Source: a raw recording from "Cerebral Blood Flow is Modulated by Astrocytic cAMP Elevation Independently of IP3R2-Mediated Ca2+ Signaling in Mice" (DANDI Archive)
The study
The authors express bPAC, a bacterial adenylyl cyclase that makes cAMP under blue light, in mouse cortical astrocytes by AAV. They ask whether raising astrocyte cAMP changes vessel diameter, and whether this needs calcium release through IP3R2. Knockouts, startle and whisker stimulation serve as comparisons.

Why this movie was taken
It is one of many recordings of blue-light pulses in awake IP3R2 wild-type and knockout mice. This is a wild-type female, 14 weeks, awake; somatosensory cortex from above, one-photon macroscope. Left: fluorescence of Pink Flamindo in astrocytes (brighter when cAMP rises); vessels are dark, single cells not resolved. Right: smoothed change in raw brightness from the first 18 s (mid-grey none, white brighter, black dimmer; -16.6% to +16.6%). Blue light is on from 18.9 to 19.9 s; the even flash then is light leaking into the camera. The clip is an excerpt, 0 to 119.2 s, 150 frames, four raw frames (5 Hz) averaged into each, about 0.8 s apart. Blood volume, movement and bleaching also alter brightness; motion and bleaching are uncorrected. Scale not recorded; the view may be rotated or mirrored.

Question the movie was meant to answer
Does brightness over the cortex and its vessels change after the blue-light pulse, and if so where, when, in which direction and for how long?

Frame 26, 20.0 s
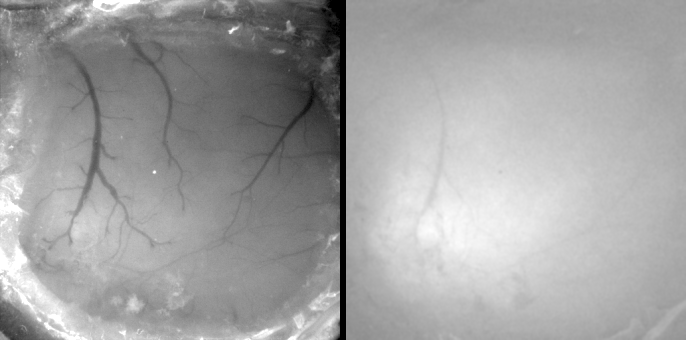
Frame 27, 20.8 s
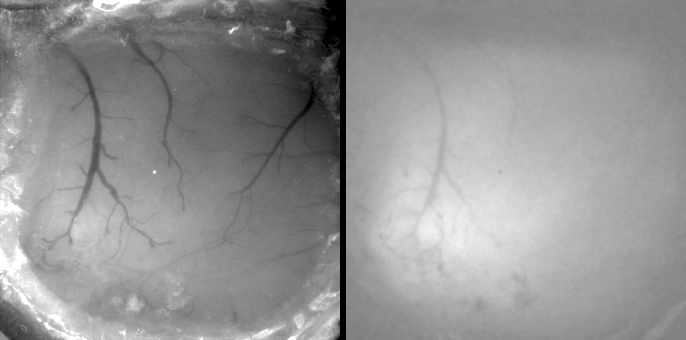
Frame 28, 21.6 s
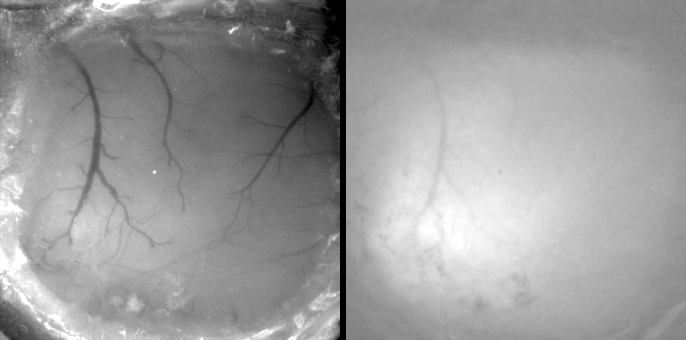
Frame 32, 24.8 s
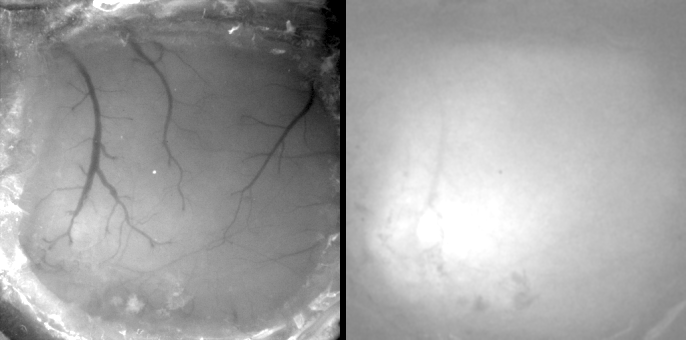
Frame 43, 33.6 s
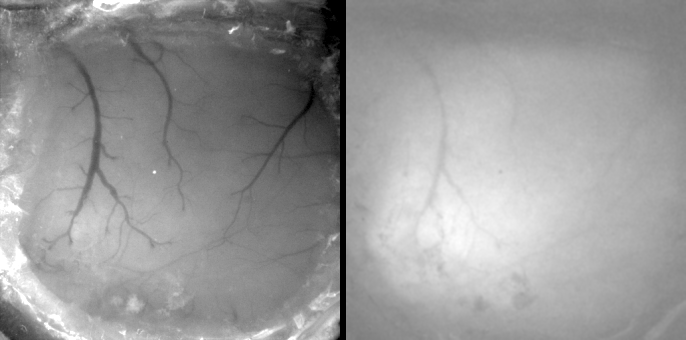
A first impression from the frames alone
A sharply bordered oval of tissue appears faster both in its rise and in its fall. The oval is already among the brightest tissue at 20.0 and 20.8 s. The neighbouring patch catches up by 24.8 to 30.4 s. The oval is visibly dimmer at 36.8 s, well before the difference at 56.8 s discussed in the notes, and is a dark hollow with a crisp edge by 52.8 s. Faster kinetics in both directions suit a real difference in cAMP turnover, or a different cell population or depth, better than sensor saturation on the slow side alone. An edge that stays crisp in one-photon light implies a superficial boundary, because scattering would blur a deep one. The raw image shows a distinct paler oval there, so it could be an injection site, reactive astrocytes, a meningeal membrane or labelled meningeal cells.

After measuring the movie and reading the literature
One patch of cortex loses cAMP signal sooner
After a flash of blue light raised cAMP in mouse brain astrocytes, one rounded patch of cortex lost the signal about 5 to 6 seconds sooner than its neighbour in both recordings of this one mouse without clearly rising sooner, and the spots that look similar in two of four other mice could also be a local change in brightness.

What could not be tested comes first. No dose series, phosphodiesterase inhibitor, haemoglobin channel, injection coordinates or histology is available, and the source paper could not be opened. Cause and mechanism are therefore untested.

What is seen is an early fall in one mouse, in 2 of 2 recordings. After a one-second blue pulse, cAMP-sensor brightness rises over the window and stays high for about 20 s. A rounded hollow containing a small pale oval then falls to half about 31 s after light-off, against 37 s just across the border (30 against 35 s in the second recording). Cortex with half the amplitude lasts longer, so response size is not the reason. Unclipped data were used, motion is negligible, and scaling plus a constant offset fits badly. A blind search ranks a spot on the pale oval as the fastest in both recordings. Averaging to 0.8 s cannot create such a difference within the same frames. A local, changing blood absorption remains possible.

The faster rise is not supported. Oval and neighbour reach the same share of peak over the first four frames. Small leads, up to 0.04 of peak, appear in some comparisons and not others, and a lead below one frame would be hidden. Greater amplitude, blue leak and display clipping account for the impression. The sharp edge is largely a dark line visible early; the decay border is broad.

Other mice give limited support. Two of four have early-fading spots on pale patches, one of them a knockout. But a constant offset describes these about as well as altered timing, and a blind search puts only three of seven pale patches, in four mice, among the five fastest places in their movies. I therefore make no general claim about injection sites or IP3R2.

The best reading, at about even odds, is tissue altered by injection or surgery. Why it fades early is open: less cAMP made predicts a time shift, faster removal a stretch, and the fits favour the stretch in one recording and neither in the other. The proposed faster turnover in both directions is not supported.

The nearest paper opened shows that this enzyme and sensor give dose-dependent duration in cultured cells. What remains is a local case in living cortex, in one mouse. Its practical use is modest: averages over a whole window can mix regions with different decay times.

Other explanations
1. Less cAMP made (less enzyme or less light), normal turnover: about 40%. For: shift of about 6-7 s fits; dose-dependent duration is known in cells. Against: stretch fits better in the main movie; leaked light over the hollow is only about 9% below the right patch, a poor proxy for delivered light.
2. Faster cAMP removal in altered astrocytes: about 25%. For: stretch of 16-22%. Against: no better in the second recording; no inhibitor, dose series or markers.
3. Different cells or depth (scar, meninges): about 15%. For: pale oval. Against: broad kinetic border.
4. Local blood-volume or other brightness change: about 15% for this mouse, higher for the others. For: no haemoglobin channel; a constant offset suffices in other mice. Against here: constant offset fits badly, a common additive term leaves the hollow low, baseline fluctuation equals neighbours' and no undershoot follows. A local, time-varying absorption is not excluded.
5. Motion, clipping, averaging or debris alone: about 5% for the fall; clipping and leak do explain the apparent early lead.
(1-3 are mechanisms, and can hold with or without an injection site.)

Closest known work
Nearest: PMC5544736 (passages opened). Same sensor and enzyme in HeLa cells; peak and duration depend on blue-light duration. Left as new: a local difference in duration within living cortex, in one mouse.
PMC10944330 (passages opened): gliosis near AAV8 injection sites, scaling with expression. Differs: neuronal promoter, no cAMP.
PMC6981284 (passages opened): Pink Flamindo in cortical astrocytes in vivo; heterogeneous response amplitude, not linked to basal probe brightness, which counts against probe level as a general explanation. Differs: noradrenergic drive, no local decay map in the passages read.
PMC10487464 (passages opened): related thinned-skull macroscope preparation with blue LED; no cAMP imaging in the passages read.
PMC12554215 (term search only): red-light cyclase in astrocytes; no matching passage on Pink Flamindo or decay.

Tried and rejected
Faster rise: not supported; leads are at most about 0.04 of peak and not consistent. Superficial boundary from a crisp edge: not supported. Motion: at most 0.1 px. Clipping as cause of the fall: rejected with unclipped data. Constant offset: rejected for the main mouse, not for the others. Common additive term: hollow remains 2.06 points low, surround 1.06; in other mice the disc is only 0.5-0.8 points below its surround, about one pixel-residual SD. Shift against stretch: inconclusive. Pale patch equals fast decay as a general rule: not supported, three of seven blind patches; local correlation of decay ratio with baseline brightness is -0.17 to -0.61 in all six movies, including one without a distinct patch. Site 1 of rec_16130290 was chosen by eye, not found by the blind patch search.
Averaging and excerpting: 0.8 s averages can hide a shorter lead but cannot make a 5-6 s difference between adjacent areas of the same frames; gamma and contrast were inverted; 8-bit coding and resizing are common to both areas. The excerpt holds one pulse per movie. Bleaching was not corrected.

